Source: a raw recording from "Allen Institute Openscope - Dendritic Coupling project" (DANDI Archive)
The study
Awake head-fixed mice, free to run on a wheel, watch Gabor sequences and natural movies whose learned patterns are violated in later sessions. It asks whether coupling between apical dendrites and somata of pyramidal neurons depends on how well visual input matches predictions.

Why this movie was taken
It is one excerpt of many sessions, not chosen for its content. Female mouse 641331 (Rbp4-Cre;Camk2a-tTA;Ai93, 183 days) has GCaMP6f in layer 5 pyramidal neurons (brighter when calcium rises). Two-photon imaging of primary visual cortex, two planes at once: left, nominal 20 µm, aimed at apical dendrites; right, nominal 345 µm, aimed at cell bodies. Bright cells can ghost between panels. Clip 0 to 39.56 s, 135 frames, about 0.3 s apart; two raw frames averaged, spatial smoothing (stronger on the right), 3-frame running mean, so brief events are blurred. Motion-corrected by the authors; contrast fixed, separate per panel. Scale not recorded. Stimuli: 'worms' reversed 0.7–9.7 s; 'Touch of Evil' reversed then forward 10.7–19.8 s; 'flower' forward 20.8–29.8 s; 'Touch of Evil' forward 30.8–39.6 s; blank between. Recorded running speed is 0 cm/s throughout.

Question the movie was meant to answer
Does calcium signal change in either plane, where and when, and does any change relate to movie onset, playback direction or the other plane?

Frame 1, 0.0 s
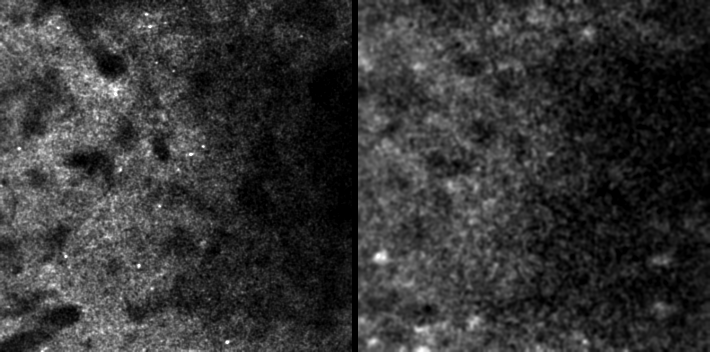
Layer 5 pyramidal neurons of an awake, resting mouse's visual cortex are at a pre-movie baseline here, with the first clip due at 0.7 s. Each cell spans both planes in principle: its soma sits deep, and its apical dendrite climbs to branch into a tuft near the surface. In other work, the tuft receives much of the feedback from higher areas while basal dendrites and soma receive more feedforward drive, and dendritic calcium spikes or back-propagating action potentials can link the two. The experiment asks whether that link depends on how well visual input fits learned expectation.

In the superficial plane, GCaMP6f gives a diffuse haze, probably from many unresolved fine tuft branches, interrupted by dark, unlabelled blood vessels. The small bright points could be dendrites in cross-section, but one frame cannot show whether they are active. The deep plane is mottled, with a few brighter spots that may be somata or dendrites with raised calcium or simply more indicator; ghosting from the other plane is also possible. Both planes dim toward the same side, which probably reflects optics or tissue access, so weak signal there does not mean silent neurons. Activity will have to be judged from changes against this baseline.

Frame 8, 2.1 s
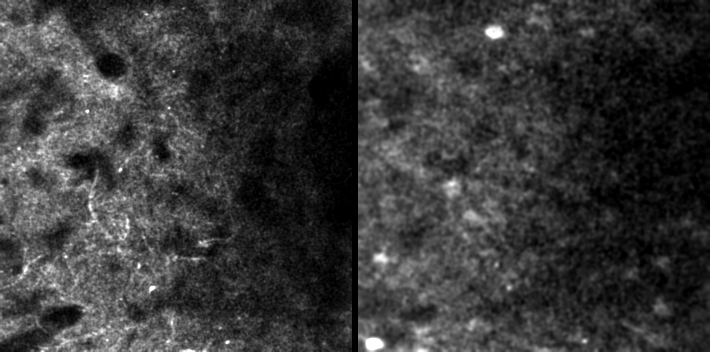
Several layer 5 neurons and many tuft branches raise calcium within about a second and a half of the first clip's start. At 1.5 s a set of thin, separate tuft branches lights up together, and a deep cell near the field's edge becomes very bright; allowing for the running mean, both belong mostly to a moment near 1.8 s, about 1.1 s after clip onset. A second strong soma follows at about 2.1 s, briefly ring-shaped, as expected when the nucleus excludes GCaMP6f. Two weaker deep spots are brighter by 0.9–1.2 s, but the deep plane is still slightly displaced then and one of them begins to brighten before the clip, so they are poor evidence for a visual response.

The branches' shared onset suggests a dendritic calcium spike or back-propagating action potentials spreading through one tuft, or several neurons active together. In other work on V1 layer 5 cells, most tuft events were global rather than confined to one branch (PMC6974354). The edge cell's timing makes it a candidate parent, but none of the branches can be traced to a soma. A visual response to onset is plausible, but one trial cannot exclude spontaneous activity. Some of the smallest deep points match bright superficial ones in position, so they are probably ghosts; the strong somata have no such match.

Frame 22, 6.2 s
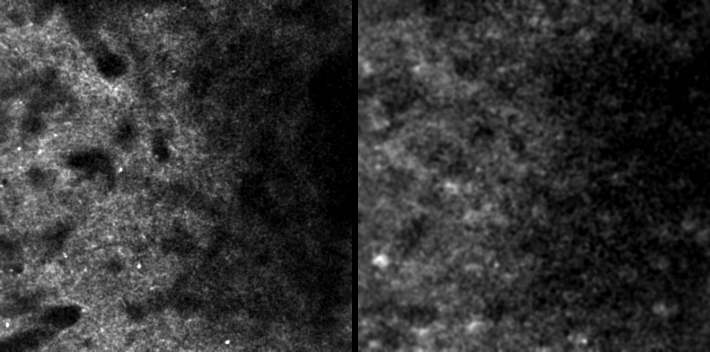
The early burst of activity dies away while the first clip is still playing, so neither plane shows a response sustained for the whole movie. The thin tuft branches have lost their contrast by 2.4 s while the vessels look unchanged, so falling calcium explains the loss better than a focus shift. The second strong soma has mostly faded by 2.7 s. The cell at the field's edge stays bright to about 3 s and fades over the next few seconds, perhaps because it fired more spikes. Pumps and exchangers clear calcium after firing, and GCaMP6f dims with some lag.

Activity then becomes sparse and scattered. One deep cell brightens from 3.8 s and is fading by 4.7 s; another near the lower edge brightens at 5.3–5.9 s. In the superficial plane a short oblique stretch lights faintly at 3.5 s, and a thin curved process near the round vessel lights along its length at about 5.0–5.6 s. The second dendritic signal overlaps the second deep cell in time, but no trunk joins them and no widespread tuft event occurs. One deep spot stays bright throughout, so it probably reflects high indicator or resting calcium.

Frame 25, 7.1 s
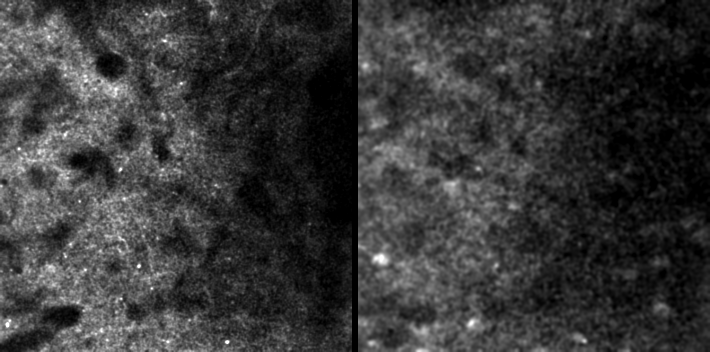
A few fine tuft processes brighten again late in the first clip, probably from modest dendritic calcium entry, far weaker than the early burst. From 6.8 s, and more clearly at 7.1 s, a thin curving process and scattered bright points emerge in the superficial plane; one of the points was already bright near 5.6 s. The larger vessels keep their outlines and neither plane's fine structure changes as a whole, so a depth shift is not needed to explain this, although a very slight one cannot be excluded. The diffuse signal also rises a little in both planes at once, which could be pooled activity in many unresolved processes or a shared optical change.

The deep layer 5 cells show no matching strong response. The persistent spot holds steady, while a newly clear small point matches a bright superficial one, so it is probably a ghost.

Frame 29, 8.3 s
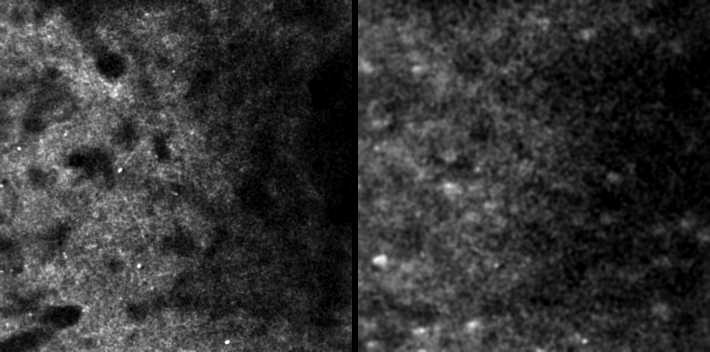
The fine tuft processes that emerged around 7 s are mostly lost again by 7.7 s, as calcium clearance after brief dendritic activity would produce. The vessels keep their outlines through the change, which makes movement in depth the weaker explanation. The diffuse signal also falls back in both planes by 8.3 s. Any other superficial processes at 7.7–8.3 s are too faint to call.

In the deep plane, a faint ring-shaped profile, probably a layer 5 soma with an indicator-poor nucleus, appears by 7.7 s beside a dark shadow and persists to 8.3 s. Modest spiking is a reasonable reading, because its surroundings do not change with it. Neither plane repeats the strong early burst, and no clip began or ended here.

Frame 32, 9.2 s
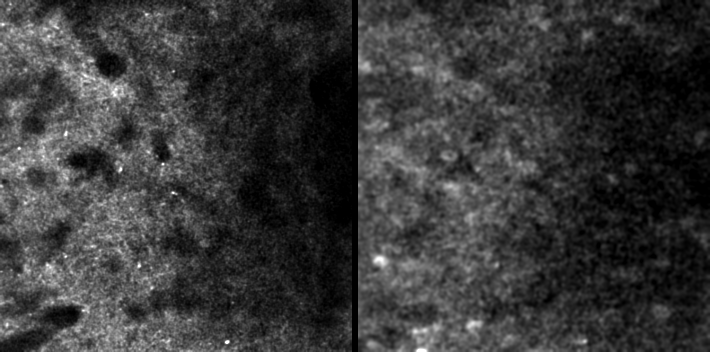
Layer 5 cells show no coordinated response in the last second or so of the first clip, which is still playing, only a few local signals. In the superficial plane, a short dendrite-like segment brightens from 8.6 s and is still bright at 9.2 s, outlasting the flashes of the early burst. It may be a local calcium rise, or the only stretch of a larger active branch that lies in the imaged plane. The general structure of both planes is unchanged, so movement is not needed to explain it.

In the deep plane, the ring-shaped soma beside the dark shadow is faintly visible again by 9.2 s, and the persistent bright spot keeps its strength, as a high-indicator cell would. One deep spot at the lower edge brightens by 9.2 s. It is the best candidate for a single-cell calcium rise, but the frame's edge cuts it off, so movement into view remains possible. No branching tuft pattern lights up with it, so coupling between planes cannot be inferred.

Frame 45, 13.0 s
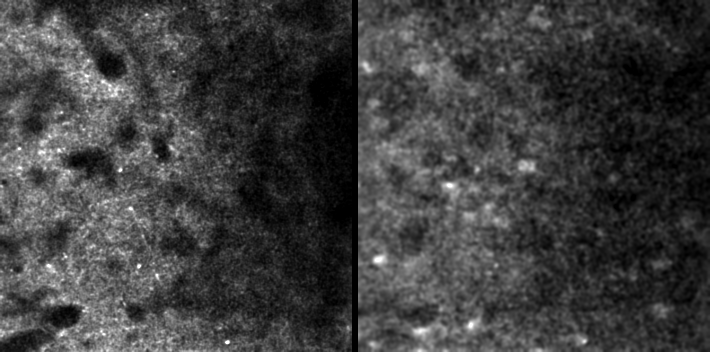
Layer 5 cells show no rapid shared response to the second clip, unlike the burst after the first. The lower-edge cell stays bright through the blank and into the clip's first moments, and two weaker deep profiles peak singly, one near the upper edge at about 10.0 s and one cut by the side edge near 10.6 s. They do not rise together and the first began before the blank, so they are not a clear offset response. The clip starts at 10.7 s; these signals have faded by 11.8 s, and neither plane has produced a burst.

By 12.4 s a deep soma-sized profile is clearly bright, and it remains so at 13.0 s. A second spot becomes compact and bright at 13.0 s, and the ring-shaped soma faintly returns. These are plausible single-cell calcium rises. In the superficial plane only a few isolated points brighten, with no branching tuft pattern. From about 12 s the diffuse signal swells in both planes at once, reaching its highest level of the movie so far at 13.0 s. The lower vessel keeps its outline, so this is not an obvious depth shift; pooled activity in many fine processes is possible, as is a shared optical change.

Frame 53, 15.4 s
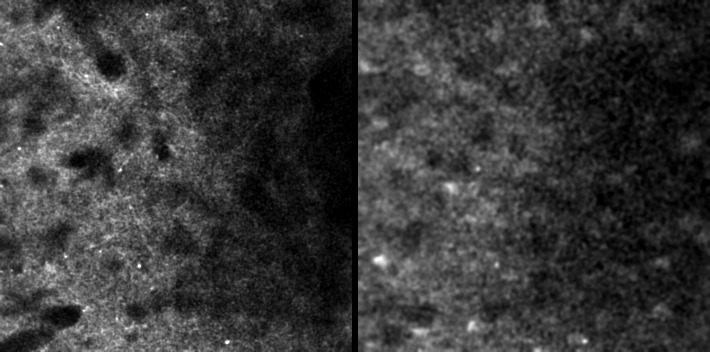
Individual layer 5 neurons raise calcium one after another about 2.5–4 s into the second clip, with no shared burst. A deep cell in the dim part of the field appears at 13.3 s, is strong at 13.6–14.2 s and is gone by 15.1 s. A second, near the upper edge, emerges by 13.9 s, becomes a clear ring with a dark nucleus at 14.5 s and is faint by 15.1 s. It sits where the second strong soma of the first clip's burst did, so the same neuron fires here in a different movie and at a different delay. The staggered peaks and quick decay fit brief, separate spike bursts. These cells could be tuned to particular movie moments or firing spontaneously; only repeats would tell.

The soma that was bright at 13.0 s fades over the following second, as do the isolated superficial points. No branching tuft pattern accompanies either new soma. Their tufts may lie outside the imaged plane, or their spikes may have failed to bring detectable calcium into the tuft. The diffuse signal stays raised in both planes until about 15 s, then drops back together.

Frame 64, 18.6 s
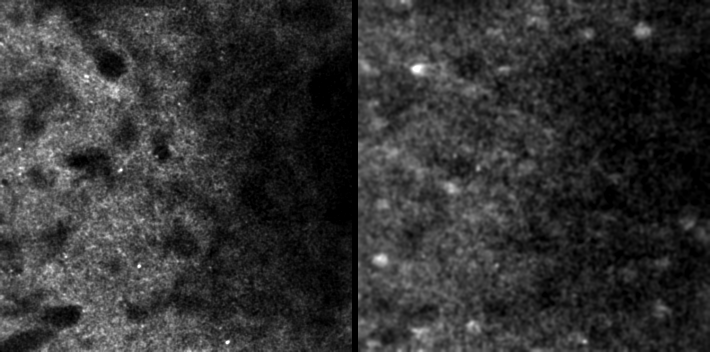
Layer 5 tuft branches raise calcium about 6.5 s into the second clip, in the clearest dendritic event since the early burst. Cells and branches are quiet through about 16 s. By 17.1 s a long thin dendrite, forked at one end, is bright along its visible length; a shorter process near the round vessel and a fragment at the far lower corner light with it, so either one widely branched tuft or more than one neuron is involved. All are bright at 17.4 s and the long one is lost by 17.7 s. Allowing for the running mean, the long branch was bright for little more than one sample near 17.1 s. The vessels beside it keep their outlines, so calcium entry explains this better than refocusing. A dendritic spike or back-propagating action potentials could light such lengths together.

Two deep cells brighten in the same moment, peak near 17.4 s and fade more slowly than the branches. Either could be a parent, but no connecting trunk is visible, and at this sampling near-simultaneous timing cannot show coupling. A third soma, faint before, becomes very bright by 18.0 s, and another appears by 18.6 s, neither with an obvious tuft event. The clip's switch from reversed to forward play is not timed here, so playback direction cannot be credited.

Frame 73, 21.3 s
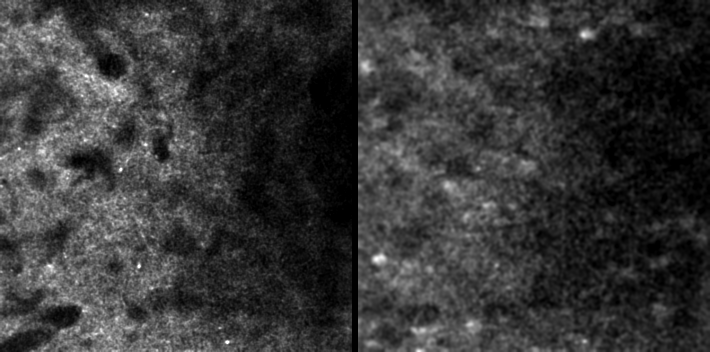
Layer 5 neurons fall quiet as the second clip ends, then a few raise calcium again soon after the third begins. The soma that was brightest at 18.6 s is already fading at 18.9 s and is nearly lost by 19.5 s, as is the cell near the upper edge. This decay, which fits GCaMP6f after a brief spike burst, starts before the clip stops at 19.8 s, so it is not an offset response. Both planes stay quiet through the blank.

By 21.3 s, half a second into the flower clip, a deep cell near the upper edge that was faint at 18.6 s becomes bright and compact; a profile at the side edge and one mid-field spot are only beginning to brighten. No tuft branch lights up. An onset response is plausible, though spontaneous firing is not excluded. The vessels and deep shadows hold their places, so these are better read as calcium rises than as refocusing.

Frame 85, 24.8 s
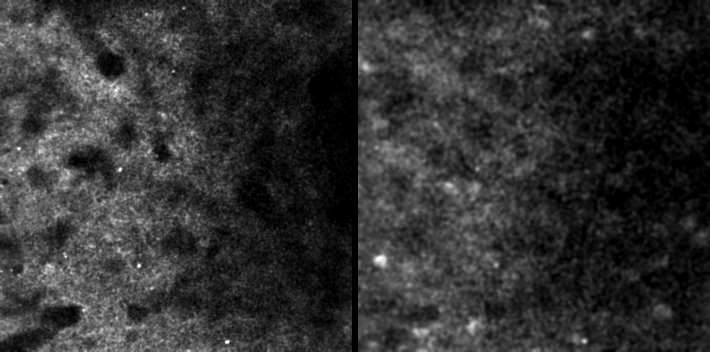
Layer 5 neurons give their strongest group activity since the first clip's burst, about 1 s into the flower clip. By 21.8 s, the side-edge cell and a mid-field cell are very bright, only half a second after they were barely visible. The edge cell is weak by 23.0 s, while the mid-field cell lasts until about 23.3 s, a fast rise and slower decay that fit spike bursts followed by calcium clearance. Another upper cell, apparently the one that appeared at 18.6 s, joins by 22.4 s, and two more peak near 23.6 s.

Tuft branches join in succession. A short process on the side-edge flank of the field lights at about 22.4 s, another near the upper edge at 22.7–23.3 s, and longer ones at 23.3–23.9 s; nearly all have faded by 24.2 s. Major vessels hold their outlines, favouring dendritic calcium entry. The later branches lag the first somata too much for simple back-propagation from their opening spikes, but several somata are active or rising when branches light, so more than one is a possible parent and no trunk is visible. Two onset-linked bursts suggest visual drive, but the second clip produced none.

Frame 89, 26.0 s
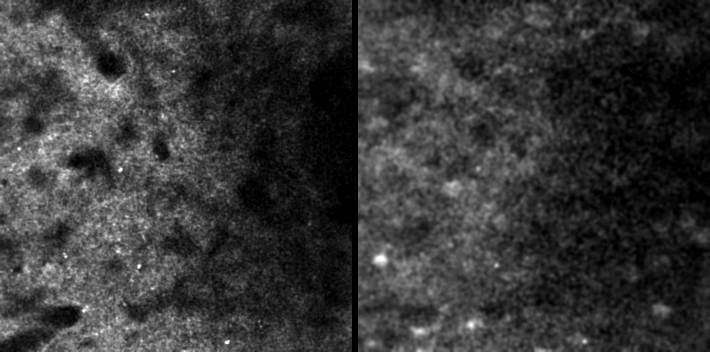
Layer 5 neurons return to near baseline about 4–5 s into the flower clip, so the group activity after its start is not sustained, much as in the first clip. The deep cell near the upper edge dims gradually and is nearly lost by 25.7–26.0 s, and a weaker mid-field spot fades by about 25.4 s. These slow losses fit calcium clearance with little further spiking. No tuft branch lights up.

The remaining differences between frames are small: the vessels and deep shadows hold their places, the persistent bright cell barely changes, again suggesting high indicator or resting calcium, and the diffuse signal in both planes dips near 25 s and recovers by 26 s. The flower movie is still playing, so its continued presence alone does not keep these cells strongly active. Quiet here means no large calcium signal; with GCaMP6f in transgenic mice, single spikes often go undetected (PMC8060029).

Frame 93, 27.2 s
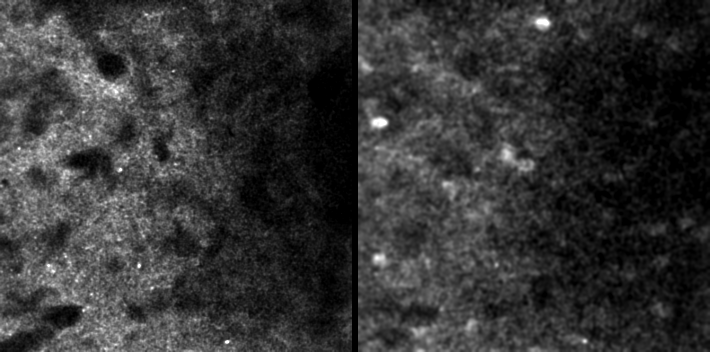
At least three layer 5 neurons raise calcium together about 5.5–6 s into the flower clip, ending the lull with a group event as strong as those after clip onsets, but with no new onset. The deep cell near the upper edge begins to brighten at 26.3 s, the one at the side edge by 26.6 s, and a mid-field soma with them; all are bright by 27.2 s, and an adjoining ring-like profile strengthens more modestly. The side-edge cell lies well away from the one that responded near the flower clip's start, so this is a different neuron. None of the strong cells has a bright superficial counterpart, so ghosting is unlikely. Their climb fits spike bursts, but the running mean would stretch even an abrupt rise, so their order is uncertain. A particular movie moment or spontaneous co-activity could be responsible.

Vessels and deep shadows hold their places, so a depth shift is not needed. No tuft branch lights up clearly, so these somatic rises have no visible dendritic partner in this interval.

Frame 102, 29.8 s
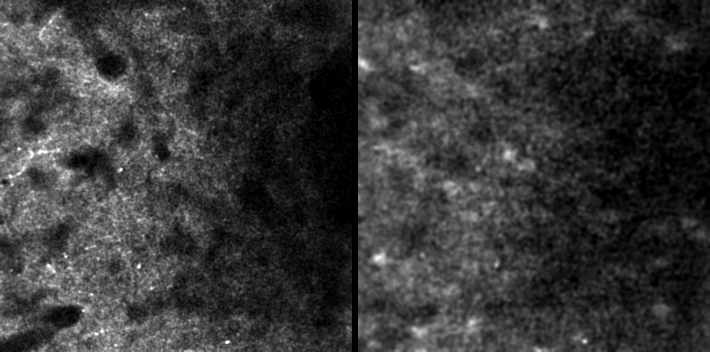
Two layer 5 somata clear their calcium while tuft branches activate later, near the end of the flower clip. The side-edge soma drops by 27.8 s and is faint by 28.3 s; the upper-edge soma stays strong until about 28.6 s, then fades by 29.5 s, perhaps after more prolonged spiking.

A short process beside the round vessel lights at 27.5–28.0 s, while the upper-edge soma is near its peak, and a short row of superficial points appears near the lower edge at 28.9 s. A long thin dendrite then becomes visible at 29.5 s and is bright along its length at 29.8 s, with another branch near the upper corner. Local dendritic spikes or back-propagating action potentials could do this. Vessels hold their outlines, favouring calcium entry. The branches emerge too late for simple back-propagation from the onset of the two earlier somatic rises, but one mid-field soma, active near 27 s, brightens again with them and is a possible parent; no trunk shows this. Another edge-cut deep profile also brightens by 29.5 s.

Allowing for the running mean, the branches light mainly at about 29.8 s, when the clip ends, so this timing alone neither links them to the offset nor separates them from it.

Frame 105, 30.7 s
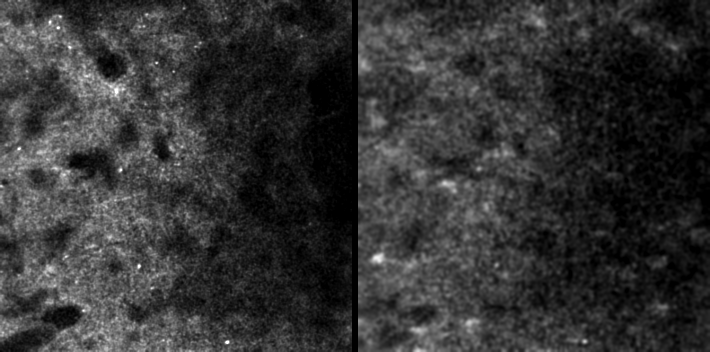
Layer 5 tuft branches lose their signal during the blank before the fourth clip, most simply because a brief dendritic calcium rise has ended. The long dendrite and the branch near the upper corner are still bright at 30.1 s, mostly lost by 30.4 s and gone by 30.7 s. Allowing for the running mean, they were strongly active for only one sample, near 29.8 s, with a smaller remainder at the next, so the sudden disappearance partly reflects averaging. The vessels do not change shape with them, which argues against a substantial depth shift. A few separate bright points remain or appear where the corner branch was; these could be other processes crossing the plane, and a very slight movement cannot be excluded.

In the deep plane, the mid-field soma peaks by 30.1 s and then dims over about half a second, outlasting the branches, as somatic calcium often does. The persistent cell stays bright. Neither plane shows a clear shared offset response, leaving a fairly quiet baseline just before the next clip at 30.8 s.

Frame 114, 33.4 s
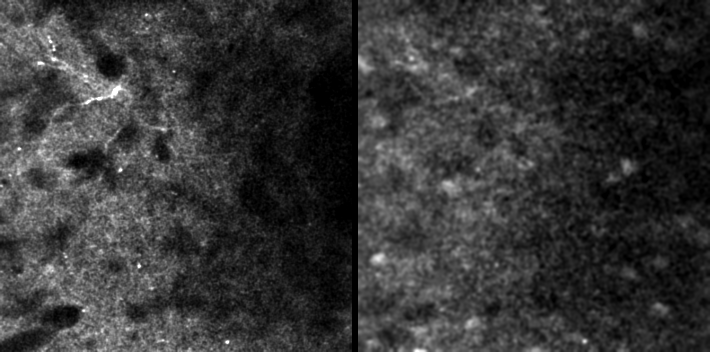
Several branches that may belong to one layer 5 tuft raise calcium together about 2.5 s into the fourth clip, well after its onset. By 33.1 s branches light faintly beside the round vessel, and at 33.4 s beaded and continuous stretches are bright, several converging on a spot already visible at 30.7 s, perhaps a branch point. Nearby vessels hold their outlines, favouring dendritic calcium entry, by a dendritic spike or back-propagating action potentials, over refocusing.

The deep plane responds sooner but sparsely: one soma near the upper edge is bright by 31.3 s, peaks near 31.6 s and has mostly faded by 32.5 s, too early to be an obvious partner. It is the same neuron that peaked near 23.6 s in the flower clip. Two weaker cells follow, one at the lower edge near 31.9 s and one near the upper edge at 32.2–32.8 s. A small soma and adjoining spots in the dim region emerge at 33.1–33.4 s with the tuft, but no trunk links them. Faint deep streaks matching the branches are probably ghosts. One strong early soma is weak evidence for an onset or direction effect.

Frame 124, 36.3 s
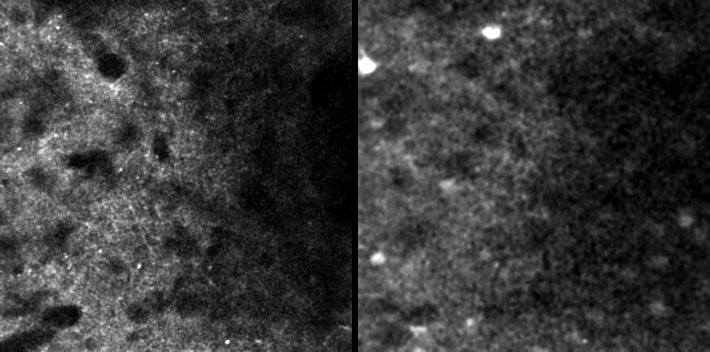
The layer 5 tuft clears its calcium with its vessels almost unchanged, and two somata then fire strongly together. The branches stay bright to 34.0 s, weaken by 34.2 s and are largely gone by 34.8 s, supporting a dendritic calcium event over refocusing. The deep streaks vanish with them, as expected of ghosts. A soma in the dim region peaks around 34.0–34.2 s and is lost by 35.4 s, slightly outlasting the tuft; it could be a parent, but no trunk shows this.

Activity then passes between single somata: one near the far side edge peaks around 34.8 s, and a lower-edge cell is bright at 35.4–35.7 s. By 36.3 s an upper-edge and a side-edge cell, faint at 35.4 s, are intensely bright. They are not the pair active near 27 s: both sit well away from those cells. The upper-edge neuron is the one that fired in the first clip's burst and again at 14.5 s, and the side-edge neuron is the one active near 21.8 s, so cells that earlier fired apart now fire together. A chance overlap or shared input could bring this about. Thin, faint superficial processes become more visible from 36.0 s; they are far weaker than the tuft event before them, so a dendritic partner is uncertain.

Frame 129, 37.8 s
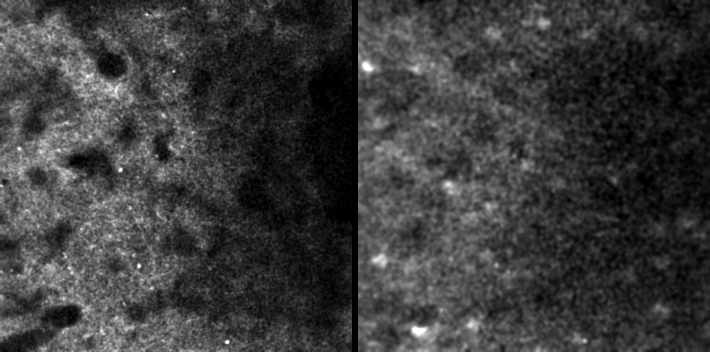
The two strongly active layer 5 somata stop at different times: the upper-edge cell stays intense to about 36.9 s, then falls quickly and is nearly lost by 37.5 s, while the side-edge cell shrinks gradually and is still visible at 37.8 s. Each one's calcium lasts for its own time, whether because spiking lasted longer in one or because clearance differs. Their earlier events were in different clips, so a fixed, image-locked sequence is unlikely.

A smaller deep cell beside the upper-edge one brightens by 36.9 s and fades by 37.8 s. It sits exactly where the upper-edge cell of the 27 s event did, so that neuron is active again, weaker and without its earlier side-edge partner. The lower-edge cell, weak at 37.2 s, becomes bright at 37.8 s, so single-cell activity continues mid-clip. The thin superficial processes seen around 36.6 s fade, and no bright branching tuft pattern accompanies any of these cells. The diffuse signal rises gently in both planes over the same period.

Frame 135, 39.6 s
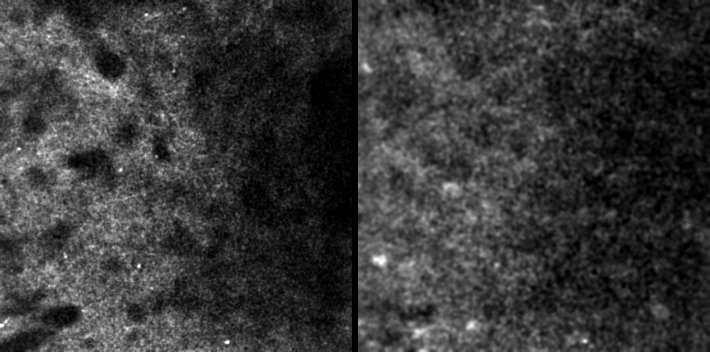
The layer 5 neurons wind down as the fourth clip nears its end, with each cell clearing calcium at its own pace and no new strong somatic event. The lower-edge cell holds its signal to 38.4 s, then drops to a faint remnant by 39.0 s. The side-edge cell fades gradually and is only weak by 39.6 s, long after the upper-edge cell that fired with it at 36.3 s. Both declines begin before the clip ends, so they are not offset responses.

A mid-field deep profile brightens modestly at 39.3–39.6 s, and an edge-cut superficial spot appears with it. The last frame averages fewer samples and is noisier, so small changes there carry little weight. The persistent cell stays bright.

Across the excerpt, two clip starts preceded group activity and two did not clearly do so, while equally strong groups also arose mid-clip. Sparse somatic and tuft events overlapped at times, without a traceable trunk or a demonstrable direction effect.

